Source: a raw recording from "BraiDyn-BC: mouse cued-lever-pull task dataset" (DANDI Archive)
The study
25 water-restricted, head-fixed mice were trained over 15 sessions to pull a lever with the right forelimb within 1 s of a tone and hold it for water, while the dorsal cortex was imaged. The collection was made to relate cortex-wide activity to movement and to behavioural change during learning.

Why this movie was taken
It is one unselected excerpt of many, and may be uneventful. Awake female VGluT1-Cre::Ai162 mouse VG1-GC#125, training day 13 (56 of 143 trials rewarded). GCaMP6s in excitatory neurons is seen through intact skull as population calcium signal, not single cells. Olfactory bulbs top, visual cortex bottom, left hemisphere left. Left panel: blue-excited fluorescence, fixed contrast. Right panel: blue minus violet dF/F against each pixel's 25th percentile in this clip, -5.3% (black) to +33.5% (white); some blood-flow signal remains on vessels. 199 frames, 0-59.4 s, about 0.3 s apart, each averaging 9 raw frames, so faster changes are blurred. Spatial scale not recorded. A 0.2 s tone at 3.8 s preceded a successful pull; water at 4.3 s. Lever pulled at 4.3-6.3 s and repeatedly until 57.6 s without further listed tones or water; lick contacts at 0.7 s and in bouts from 4.3 s.

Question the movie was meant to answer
Where and when does dorsal cortical activity change, if at all, around the tone, water, lever pulls, licking and body movement?

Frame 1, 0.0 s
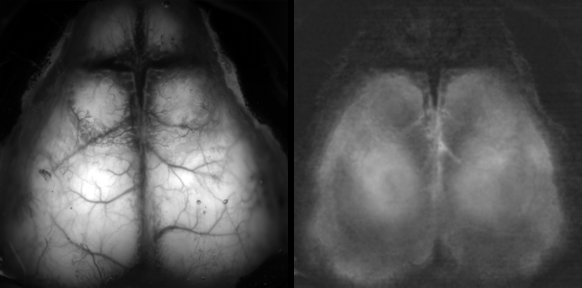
The dorsal cortex of an awake mouse is seen here through intact skull, from frontal motor areas behind the olfactory bulbs, through the somatosensory areas, to visual cortex at the back. Excitatory neurons carry GCaMP6s, so firing lets calcium in and raises fluorescence; each point pools many cells, dendrites and axons, and the slow indicator outlasts the spikes. In other work, a learned reach or pull engages motor and somatosensory cortex, with forelimb areas opposite the moving limb (here the left hemisphere), while licking and general movement recruit both hemispheres broadly. The coming tone, pull and water test how these contributions combine in a trained but inconsistent performer.

Nearly 4 s before the tone, the cortex is already moderately active relative to its own quiet level. Signal is raised on both sides in a central patch, probably limb and trunk somatosensory cortex, somewhat stronger on the left and ringed around a dimmer core, and it extends along lateral cortex. Medial frontal and much of visual cortex are lower, and the bulbs sit near baseline. This symmetry fits spontaneous activity, or movement or arousal that is not shown here. The bright midline and its branch follow vessels, so they probably reflect blood flow rather than neurons.

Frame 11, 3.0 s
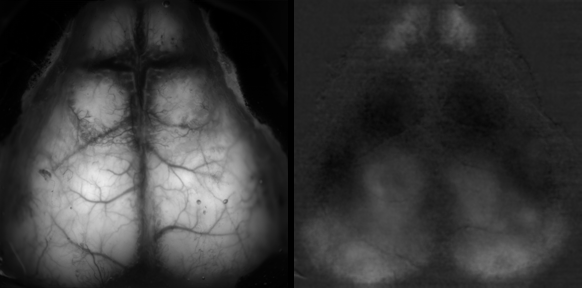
A brief, cortex-wide burst of activity passes and leaves frontal cortex quiet just before the tone. By 0.6 s excitatory populations in visual cortex and the olfactory bulbs have joined the already active somatosensory areas on both sides. Frontal and lateral signal then drops sharply by 1.5 s, while the paired central patches, probably hindlimb and trunk cortex, brighten and their dim core fills in. They fade together by 3.0 s, visual cortex and bulbs more slowly.

The burst began before the single lick at 0.7 s, so that lick cannot have started it. Its bilateral spread fits a spontaneous body movement or rise in arousal, with late limb or trunk feedback a possible reason for the central patches outlasting frontal cortex. Sniffing might drive the bulbs. The midline vessel signal also surges and disappears, so blood flow probably contributes there. Frontal and lateral cortex now sit below their quiet reference level, probably reduced firing, although imperfect blood-flow correction could deepen the dip.

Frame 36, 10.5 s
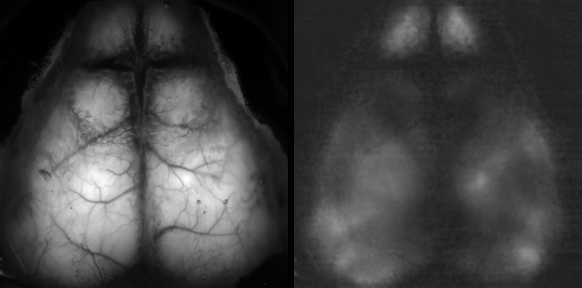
Around the tone, rewarded pull and licking, excitatory activity rises across both hemispheres, collapses, then rises again with a second, uncued lever pull. A small frontal and lateral rise at 3.6 s was already under way at 3.3 s, before the 3.8 s tone, and shrinks just after it, so no clear tone response stands out. The large frontal rise appears at 4.5 s, once pulling and licking have begun at 4.3 s, while visual cortex and bulbs had dropped. Lateral and central somatosensory cortex follow; the paired central patches peak around 6.6 s as the pull ends and frontal signal fades, and nearly everything is quiet at 8.1 s.

Frontal and lateral cortex rise again at 9.0-9.3 s, with the pull recorded at 9.2-9.7 s, and by 10.5 s signal persists mainly in somatosensory and posterolateral cortex, with a compact focus on the right. This frontal-then-somatosensory order fits movement followed by limb and trunk feedback, but licking continues throughout and no left forelimb dominance isolates the pull. Bulb signal peaks 1-2 s after the midline vessel signal, so delayed blood flow could contribute to it alongside sniffing.

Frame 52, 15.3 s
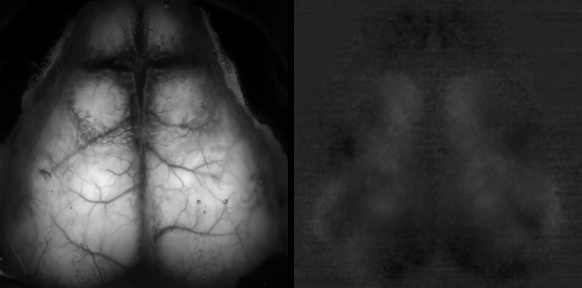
Excitatory populations across both hemispheres fall quiet together, then fire again in another broad burst before settling. Signal collapses by 11.4 s, leaving weak medial bands, probably retrosplenial cortex, and the right focus. At 12.0 s lateral and central cortex lie well below reference, probably from reduced firing, though blood-flow correction may exaggerate the depth.

Frontal and central somatosensory areas begin to recover together at 12.3 s, as the lever is pulled from 12.4 to 13.5 s, and are strongly raised with lateral cortex at 12.9 s. The raw fluorescence also brightens, so this is not solely a product of the violet subtraction. By 13.8 s frontal cortex is fading while visual and posterolateral cortex, especially on the right, are raised. By 15.3 s only faint medial frontal and parietal signal remains.

This repeats the earlier front-to-back shift with an uncued pull and no new tone or water, favouring movement over the cue or reward as its source; licking is recorded throughout, so its share cannot be separated. Bulb signal again follows the midline vessel surge and outlasts cortical activity, so a delayed blood-flow contribution remains plausible alongside sniffing.

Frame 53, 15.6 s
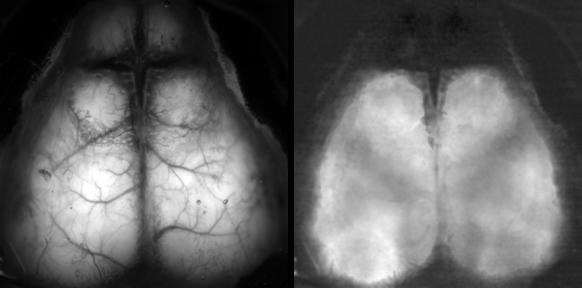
Excitatory populations across nearly the whole dorsal cortex fire almost together, taking both hemispheres from near quiet to strongly active within one 0.3 s sample. The left visual cortex is strongest, with high signal also in left medial frontal and lateral cortex on both sides, while an oblique band through central somatosensory cortex rises less. Earlier bursts favoured frontal and somatosensory areas, but here no front-to-back order is resolved.

Raw fluorescence also brightens, and the bulbs and surroundings barely change, so a light flicker is unlikely. The brain does not shift measurably either. The speed favours calcium over blood flow, and the quiet bulbs fit their earlier delayed, vessel-linked rise.

No tone or water is listed, but a lever pull begins at 15.7 s, inside this sample, and licking is continuing. Earlier pulls recruited cortex less abruptly, with visual cortex late, so this is either an unusual movement-linked burst or an abnormally synchronous discharge: some transgenic GCaMP6 lines show brief, interictal-like events, although these usually favour anterolateral cortex and are weak in visual cortex (PMC5604087). One frame cannot separate them.

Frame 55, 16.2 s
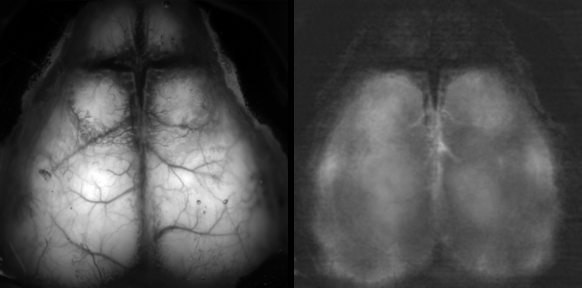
The cortex-wide burst is brief: excitatory populations in both hemispheres lose most of their signal by 16.2 s, fastest in left visual cortex, which had been strongest. What remains is patterned. Frontal cortex, the paired central patches (probably hindlimb and trunk) and a compact lateral focus on each side, possibly face-related somatosensory cortex, stay above their surroundings. That resembles the earlier bursts and fits limb or face feedback from the lever pull recorded from 15.7 to 16.2 s.

Raw fluorescence dims too, so less calcium probably explains much of the fall. However, GCaMP6s usually decays more slowly than the drop in visual cortex, so imperfect correction may have sharpened the peak. The midline vessel and its branches stand out at 15.9 s and are already fading. This is quick for a neurally driven blood-flow response, so a vascular pressure or volume change during body movement is a reasonable alternative; no brain shift is measurable here. The pull strengthens the movement reading, but a single synchronous discharge is not excluded.

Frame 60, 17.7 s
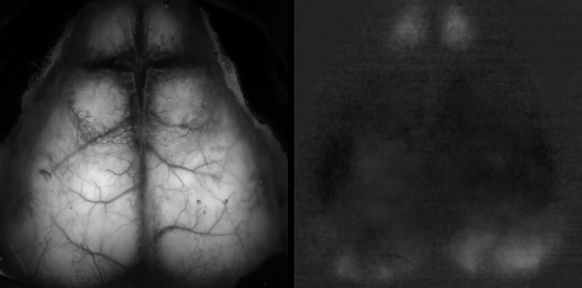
Activity moves backward across the excitatory populations of both hemispheres before most of the cortex falls quiet. Frontal signal fades first, while the left central somatosensory patch brightens again, peaking at 16.5-16.8 s; the right one only holds its level and then fades. Visual and posterolateral cortex strengthen by about 16.8-17.1 s, and by 17.7 s only the visual areas, mainly the right, and the bulbs remain raised.

This renewed rise on the left and in visual cortex does not fit passive decay from a single synchronous discharge. It returns to the front-to-back pattern of earlier bursts, and probably reflects limb or trunk feedback followed by visual recruitment through movement or arousal. A second pull is recorded at 16.8 s, after the left patch had already recovered, so that rise more likely follows the pull that ended at 16.2 s or prepares the second one. The left bias agrees with the right, lever-pulling limb.

The bulbs rise as the midline vessel signal disappears, again. Because they and visual cortex are both late, delayed blood flow may contribute to each. Left lateral cortex ends below reference, another post-burst dip that probably combines reduced firing with imperfect correction.

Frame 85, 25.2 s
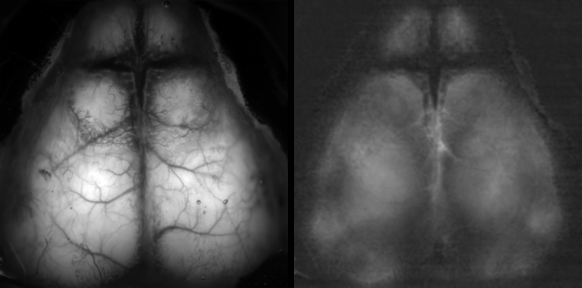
Excitatory populations in both hemispheres go through two front-to-back waves with lever pulls, a brief frontal flash without one between them, and a third rise before the last wave has cleared. Frontal cortex is active at 18.9 s, during the pull at 18.7-19.4 s. By 20.1 s it is quiet, while the paired central somatosensory patches, posterolateral and visual cortex are raised. Frontal and lateral cortex lead again with the pull at 22.4-23.4 s, and the central patches peak around 24.0 s, as a second pull is recorded at 23.9 s. The renewed frontal signal at 24.9-25.2 s has no pull of its own, though licking continues.

At 21.3 s frontal cortex jumps by about 13 percentage points on both sides in one sample, with lateral cortex, and is almost gone by 21.9 s. Central and visual cortex stay low, and no pull or lick is recorded. The body sensor is low over 20-22 s, so ordinary movement is an unlikely cause. An interictal-like discharge is possible: such events are brief, bilateral and mostly anterolateral in other GCaMP6 mice, but were absent from seven Slc17a7-Cre;Ai95 mice (PMC5604087), and this line was not tested there.

The midline vessel surges with the pull-linked waves and at 24.9 s, but not with the flash. The bulbs are raised alongside it at 18.9 and 25.2 s, so the strict alternation noted earlier does not hold.

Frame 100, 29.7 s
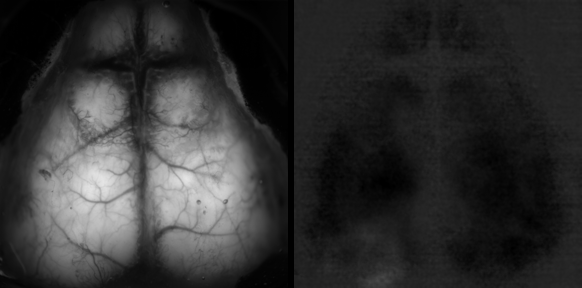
Excitatory populations finish one front-to-back wave, run through another with a lever pull, then fall quiet across both hemispheres. At 25.8 s frontal signal is fading while the paired central patches are still strong, and most of the cortex is quiet by 26.4-26.7 s. Frontal and lateral cortex rise at 27.0 s, as a pull is recorded at 27.1 s, with central somatosensory cortex catching up by 27.6 s; activity then contracts to compact central patches, probably hindlimb or trunk cortex, by 28.2 s. This again fits movement followed by limb or trunk feedback, with licking also under way. The waves come about 2.5 s apart, so their spacing varies, as expected of self-paced bouts more than a fixed rhythm.

Right visual cortex is already low as the wave starts and lies well below reference again at 28.8 s while left visual cortex does not, a difference that uniform arousal would not explain. By 29.7 s somatosensory cortex is also below reference and raw fluorescence is dimmer, supporting reduced firing, possibly exaggerated by correction.

The midline vessel flares at 27.0 s, with the frontal onset, and has largely faded by 27.6 s, so its surge again accompanies a movement-linked wave from the start. The bulbs again lag, rising at 28.2 s.

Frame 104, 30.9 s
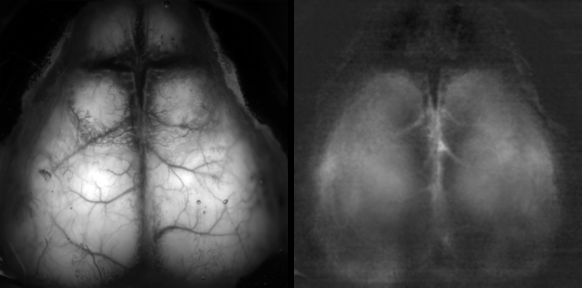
Excitatory populations leave the lull for another bilateral wave, resolved finely enough to show its order. At 30.0 s only weak medial bands, probably secondary motor and retrosplenial cortex, and left visual cortex stand above their surroundings, while left central somatosensory cortex is still well below reference. Frontal and lateral cortex rise at 30.3 s with that central region still low, in the sample in which the lever pull begins (30.5-31.1 s). Central cortex then recovers quickly, and by 30.9 s the paired central patches and a lateral focus on each side are strongest while medial frontal signal dips. Raw fluorescence brightens over the left central patch, supporting a real calcium rise.

Frontal cortex leading by roughly 0.3-0.6 s fits a movement command for the pull followed by limb, trunk and face feedback, though the sampling cannot show that frontal firing preceded the lever. The weak medial rise could be preparatory, but it is one faint sample.

The midline vessel and its branches flare at 30.3 s, before most cortical signal, and peak at 30.6 s. That is too early for blood flow driven by this wave, favouring a movement-related vascular pressure or volume change. Visual cortex is not yet recruited.

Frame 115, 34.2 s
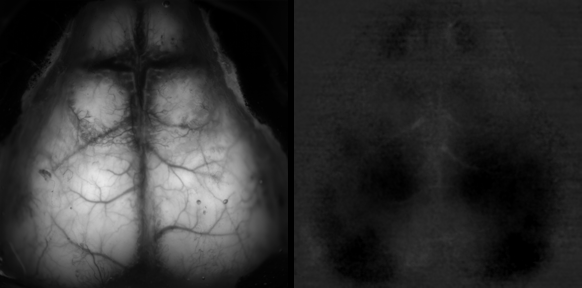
Excitatory populations in both hemispheres complete the wave and then fall below their quiet level in roughly the order they were active. As frontal signal fades at 31.5 s, the paired central patches sharpen and peak, with lateral cortex and left visual cortex also strong. This again fits limb or trunk feedback after movement. By 33.0 s only compact visual areas on each side remain raised, so visual cortex is recruited last.

The central patches that had been brightest become the deepest dips at 33.6 s, while medial, probably retrosplenial, cortex stays close to reference. By 34.2 s the dip includes lateral somatosensory cortex and the visual areas active just before. Raw fluorescence dims too. Local inhibition or adaptation could silence recently active cells, but the roughly 2 s lag in the central patches also fits activity-driven blood flow absorbing light and being incompletely corrected.

The bulbs peak at 32.1-32.4 s, about 1.5 s after the midline vessel, again allowing either sniffing or delayed blood flow.

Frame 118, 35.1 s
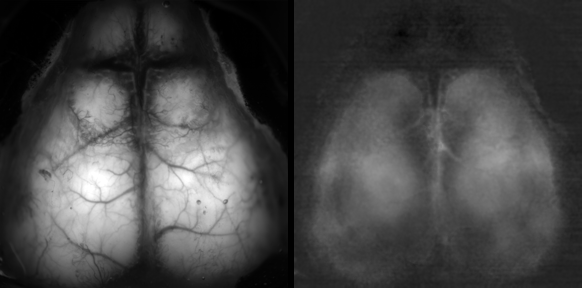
Excitatory populations in both hemispheres reverse the dip within one sample and launch another bilateral wave with a lever pull (34.5-35.1 s), about 4 s after the last one began. At 34.5 s frontal and anterolateral cortex stand highest. Central somatosensory cortex, however, has climbed from its deep trough to above reference in the same 0.3 s, so its rise may be as early and as large as the frontal one. Some of the apparent frontal lead here, and perhaps in earlier waves that began from a dip, may therefore reflect unequal starting levels rather than frontal cortex driving the others.

By 35.1 s the left central patch and right central-to-lateral somatosensory cortex are strongest, with brighter raw fluorescence supporting calcium, while medial cortex stays lower. This fits limb, trunk and face feedback during the pull and the licking that began with it, which cannot be separated.

The midline vessel and branches peak at onset and are fading by 35.1 s, again too early for flow driven by this wave. The bulbs remain below reference.

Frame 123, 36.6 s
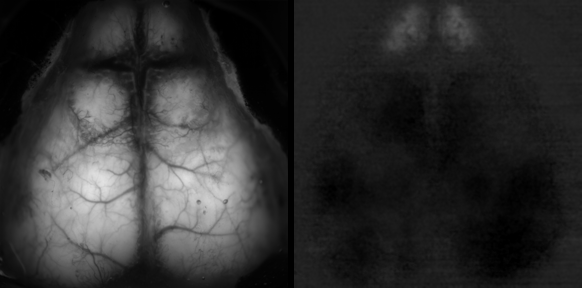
Excitatory populations in both hemispheres finish the wave and collapse from near-peak activity to below reference in about 1 s. The paired central patches, probably hindlimb and trunk cortex, peak at 35.4 s along with posterolateral and left visual cortex. Frontal cortex then fades first, the central patches outlast it at 35.7 s, and by 36.3 s almost nothing is raised. Raw fluorescence also dims, so falling calcium probably contributes. The order again fits movement followed by limb or trunk feedback.

A compact area of right lateral cortex, possibly whisker-related somatosensory cortex, drops below reference by 36.0 s while its surroundings are still raised. Local inhibition could do this, as could a local blood-volume increase. By 36.6 s the deepest dips are lateral, left medial frontal and right posterior, not in the previously brightest central patches, so the earlier link between strongest activity and deepest dip does not hold here, at least not yet.

The bulbs climb from below reference as the midline vessel signal vanishes and peak around 35.7-36.0 s, repeating their lag without separating sniffing from blood flow.

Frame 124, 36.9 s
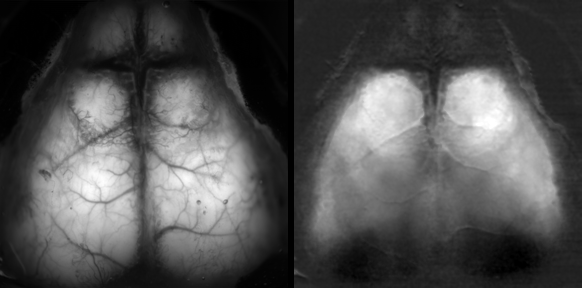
Excitatory populations in frontal cortex of both hemispheres fire abruptly and strongly, going from below reference to near the top of the range within one 0.3 s sample. The signal is strongest at the posterolateral edge of right frontal cortex, extends along lateral cortex on both sides and weakens backward, with visual cortex still below reference. Raw fluorescence brightens too, supporting a calcium rise, although the image shifts by about 0.2 pixel, so slight brain movement may sharpen the vessel edges and the pattern.

Left medial frontal cortex was among the deepest dips just before, so unequal starting levels, proposed at 35.1 s, cannot explain this frontal dominance. No lever pull has been recorded since 35.1 s, so any command would precede the movement; licking is continuing. Vigorous body movement is not supported, because the load sensor is below its session average over 36-38 s. The sudden, bilateral, anterolateral rise with little visual cortex resembles the frontal flash at 21.3 s and the interictal-like events of some GCaMP6 lines (PMC5604087), so a synchronous discharge remains possible.

The bulbs fall to near reference in the same sample, too fast for ordinary GCaMP6s decay, suggesting motion or imperfect correction contributes.

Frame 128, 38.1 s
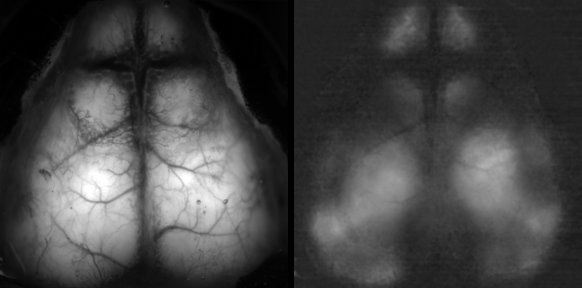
Excitatory activity passes from frontal cortex to central somatosensory cortex in both hemispheres, in a clear front-to-back wave around a brief lever pull at 37.3 s. Frontal cortex, already high before the pull, saturates the display at 37.2 s, while visual cortex is still below reference, then loses most of its signal by 37.8 s. By then the paired central patches, probably hindlimb and trunk cortex, dominate, with a smaller posterolateral focus on each side. Raw fluorescence shows the same exchange, with frontal cortex dimmer and the central patches brighter, so a real calcium shift is likely. The frontal fall is fast for GCaMP6s, however, and the image is shifted by about 0.2 pixel at the peak, so imperfect correction or motion probably inflated it.

The pull and the ordered handover fit movement followed by limb or trunk feedback. They weaken, but do not exclude, a synchronous frontal discharge, because the body sensor stays slightly below its session average while the frontal peak is the largest of the clip so far. The right patch is slightly stronger and reaches further forward, so a right-forelimb pull alone would not explain it.

The midline vessel flares at 37.2 s, with the frontal peak. The bulbs brighten by 38.1 s, once it has faded, repeating their usual lag.

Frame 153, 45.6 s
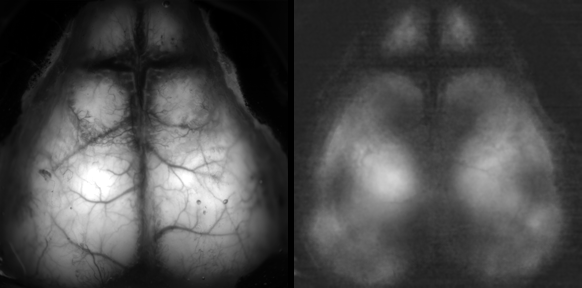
Excitatory populations in both hemispheres drop into a deep lull, run through a wave with a pull at 40.8-41.2 s, dip again, then launch another wave around the pull at 44.7-45.1 s. By 39.3 s visual cortex is far below reference while central somatosensory cortex is only slightly low. By 40.5 s this reverses: central and lateral somatosensory cortex are deepest, with dimmer raw fluorescence, and visual cortex has recovered. Visual cortex dipping first, after only modest activity, means the 34.2 s idea that areas dip in the order they were active does not hold generally. Reduced firing and imperfectly corrected blood flow both remain possible.

Frontal cortex jumps from below reference at 40.8 s, together with the midline vessel, and the left central patch peaks at 41.4 s. By 42.0 s only faint left lateral and central activity accompanies strong bulbs, and right visual cortex is briefly raised at 42.3-42.9 s.

After the next dip, frontal cortex and the vessel rise at 44.1-44.4 s, before the first pull and lick contacts at 44.7 s, which fits preparation or movement not caught by those sensors. The central patches dominate by 45.6 s, again fitting limb or trunk feedback. The left patch is now stronger, whereas the right was at 38.1 s, so the side bias varies and cannot identify right-forelimb pulls.

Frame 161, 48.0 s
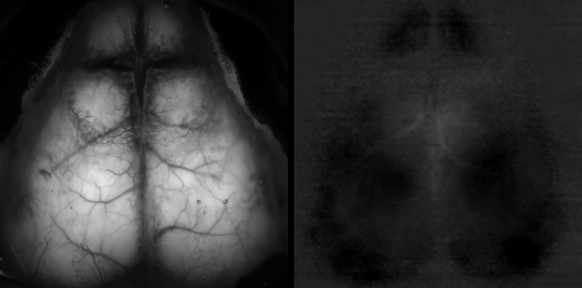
Excitatory populations in both hemispheres finish one wave, then frontal cortex rises again without the rest of the cortex following. The paired central patches are still strong at 45.9 s but have lost most of their signal by 46.5 s, with dimmer raw fluorescence, leaving compact medial visual foci that fade by 47.1 s. A right lateral area, possibly whisker-related cortex, again dips early, as at 36.0 s, so this may be a recurring local response.

Frontal and anterolateral cortex rise modestly at 47.1-47.4 s, more on the right, but central somatosensory and visual cortex sink below reference by 47.7 s and remain low at 48.0 s. Frontal activity therefore need not recruit the central patches, at least within 0.9 s. No pull or lick contact is recorded, and body movement is below its session average over 46-48 s, so a movement command without visible action, an undetected whisker or face movement, or a weak synchronous event are all open. The flash at 21.3 s was similar in place and also lacked a pull, but was more abrupt. Incompletely corrected blood flow after the preceding wave could also mask weak central activity.

The bulbs outlast the cortex, then fall below reference while the midline vessel stays only faintly raised.

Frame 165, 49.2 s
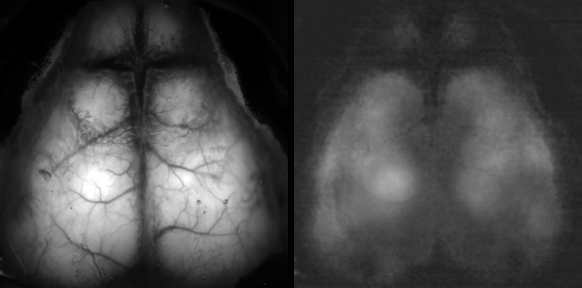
Excitatory populations in both hemispheres now run a full wave with a lever pull (48.6-49.0 s), after the frontal rise at 47.1 s that went no further. Frontal and anterolateral cortex rise again at 48.3 s, essentially before the lever moves, while the central patches are still below reference and low, so unequal starting levels cannot explain the whole frontal lead. Central cortex climbs past reference by 48.6 s, the paired patches emerge by 48.9 s, and the left one, probably hindlimb or trunk cortex, is strongest at 49.2 s. Raw fluorescence brightens there too, supporting rising calcium. Frontal and lateral cortex remain active, so this is overlap rather than a full handover.

The weaker frontal rise at 47.1 s had faded by 48.0 s; it may have been preparation or a failed start, but the gap also allows an unrelated event. Here a pull, with licking from 48.5 s, and limb or trunk feedback fit the order.

The midline vessel peaks at 48.6 s and has largely faded by 49.2 s, as the bulbs rise from well below reference, repeating their lag. Visual cortex rises only slightly above reference.

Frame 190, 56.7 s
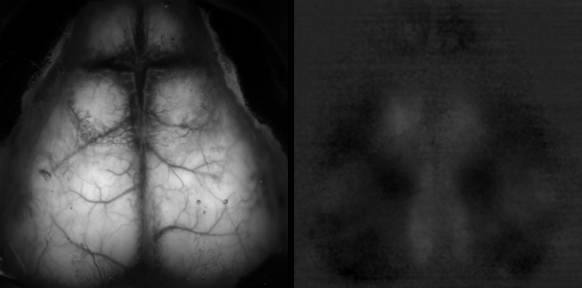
Excitatory populations in both hemispheres extend the wave through a second pull, run through another, then sink into a deep lull. With the pull at 49.9-50.2 s the paired central patches, probably hindlimb and trunk cortex, become very strong by 50.4 s, with posterolateral and visual cortex recruited; by 51.6 s frontal cortex is quiet and mainly weak central and right visual signal remains. The next wave starts at 53.4 s, as licking resumes and just before the pull at 53.6-53.9 s, with a sharp midline vessel flare. Frontal, central and visual areas are raised together at 54.3 s, and the central patches outlast frontal cortex at 55.5 s, after pulling and licking have stopped but while the body sensor averages well above its session mean. This fits continuing limb or trunk feedback.

Lateral cortex, possibly whisker-related, is deeply below reference on both sides around 52.8-53.1 s and again at 55.5 s, so the early local dip noted on the right can be bilateral. By 56.7 s the central patches are among the deepest dips. Local suppression or incompletely corrected blood flow could produce this sequence.

Weak medial frontal, probably secondary motor, and retrosplenial signal stands out in the lull, much as at 30.0 s. It could be preparation for movement or a resting pattern. The bulbs, strong at 51.6 and 55.5 s, end below reference.

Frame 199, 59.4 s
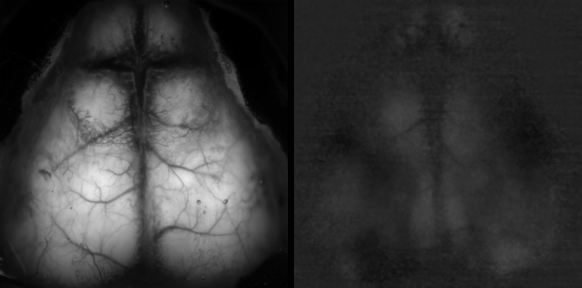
Excitatory populations in both hemispheres run one last front-to-back wave, then return to a lull. Weak frontal signal rises at 57.0 s while central somatosensory cortex is still low, as the midline vessel flares and the last lever pull (57.2-57.6 s) and licking begin. By 57.3-57.6 s frontal, lateral and central cortex are active together. Frontal signal fades by 58.2 s, leaving compact paired central patches with bright raw fluorescence, then mainly right visual cortex at 58.8 s. The patches therefore outlast the pull, so lever release, other limb or trunk movement, or slow GCaMP6s decay may sustain them.

A right lateral area, possibly whisker-related, again dips while its surroundings are raised, and the bulbs again lag the vessel.

By 59.4 s weak medial frontal and retrosplenial signal returns, now after pulling has stopped, which leans toward a resting pattern over pull preparation, though the clip ends here. Across the clip, large waves accompany the recorded pulls, while the tone and water evoked no response clearly distinct from them.

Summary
Excitatory neurons across both hemispheres of this awake mouse cycle between broad activity and lulls, reported through GCaMP6s as slow population calcium. A burst already under way at 0 s preceded the tone. Activity then rose with the rewarded pull (4.5-6.6 s), collapsed by 8.1 s and returned in waves, mostly 3-5 s apart, to the end. Nearly all the large waves coincide with recorded, uncued lever pulls.

In these waves frontal and lateral cortex usually lead, the paired central patches (probably hindlimb and trunk somatosensory cortex) follow, and visual cortex is often last. On average frontal cortex peaks 0.3-0.6 s after pull onset, central cortex at about 0.9 s and visual cortex at 1.2-1.5 s. This order fits movement followed by body feedback and arousal. Four events differ: a near-synchronous, cortex-wide rise at 15.6 s, the largest frontal rise at 36.9-37.2 s, and two frontal rises without a pull, a brief flash at 21.3 s and a weaker one at 47.1 s.

Lulls such as 34.2 s fall below the quiet reference, probably through reduced firing, with incompletely corrected blood flow contributing. At 59.4 s only weak frontal, retrosplenial and right visual signal remains.

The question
The movie answers this partly. Cortical activity changes bilaterally with lever pulls: averaged over 14 pulls, frontal and central rises exceed every one of 189 time-shifted controls. Most waves begin within about 0.4 s of pull onset, and at 36.9 and 44.1-44.4 s frontal cortex rises before the lever moves. Pulling is not separated from licking, which overlaps most pulls, or from body movement, reported here only as 2 s averages. Pulls are not required either: a burst precedes the tone, and a resting mouse without the task shows repeated frontal rises. No clear tone response is visible, because the small rise at 3.6 s began before the tone. Water coincides with the pull and first licks. The left central patch is stronger at most pulls, but visual cortex shows a similar left bias and the approximate forelimb zone does not, so this does not mark the right limb.

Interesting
1. At 21.3 s frontal and lateral cortex rose on both sides within one sample and were almost silent again 0.6 s later, with no pull, lick or midline vessel surge and little body movement. A covert command or an interictal-like discharge, as reported in some GCaMP6 lines (PMC5604087), could explain it; that study saw none in seven Slc17a7-Cre;Ai95 mice and did not test this line. Confidence is high that the event occurred and low on its cause. Field-potential recording and the full-rate images would test this.

2. Lateral areas, possibly whisker-related cortex, dipped below reference while their surroundings were still raised (36.0, 55.5 s). Local inhibition during movement could do this, as could blood volume. Confidence is moderate that the dip recurs and low on its cause. Whisker mapping, interneuron imaging and calcium-independent fluorescence controls would help.

3. The bulbs followed the midline vessel by about 1.2 s throughout this clip (correlation 0.80), but hardly did so in the same mouse on training day 11 (at most 0.17). The lag may therefore arise because both follow pulls here, rather than from a fixed blood-flow delay. Confidence is high in the lag in this clip and low on its source. Respiration recording and imaging in GFP mice would separate sniffing from blood flow.

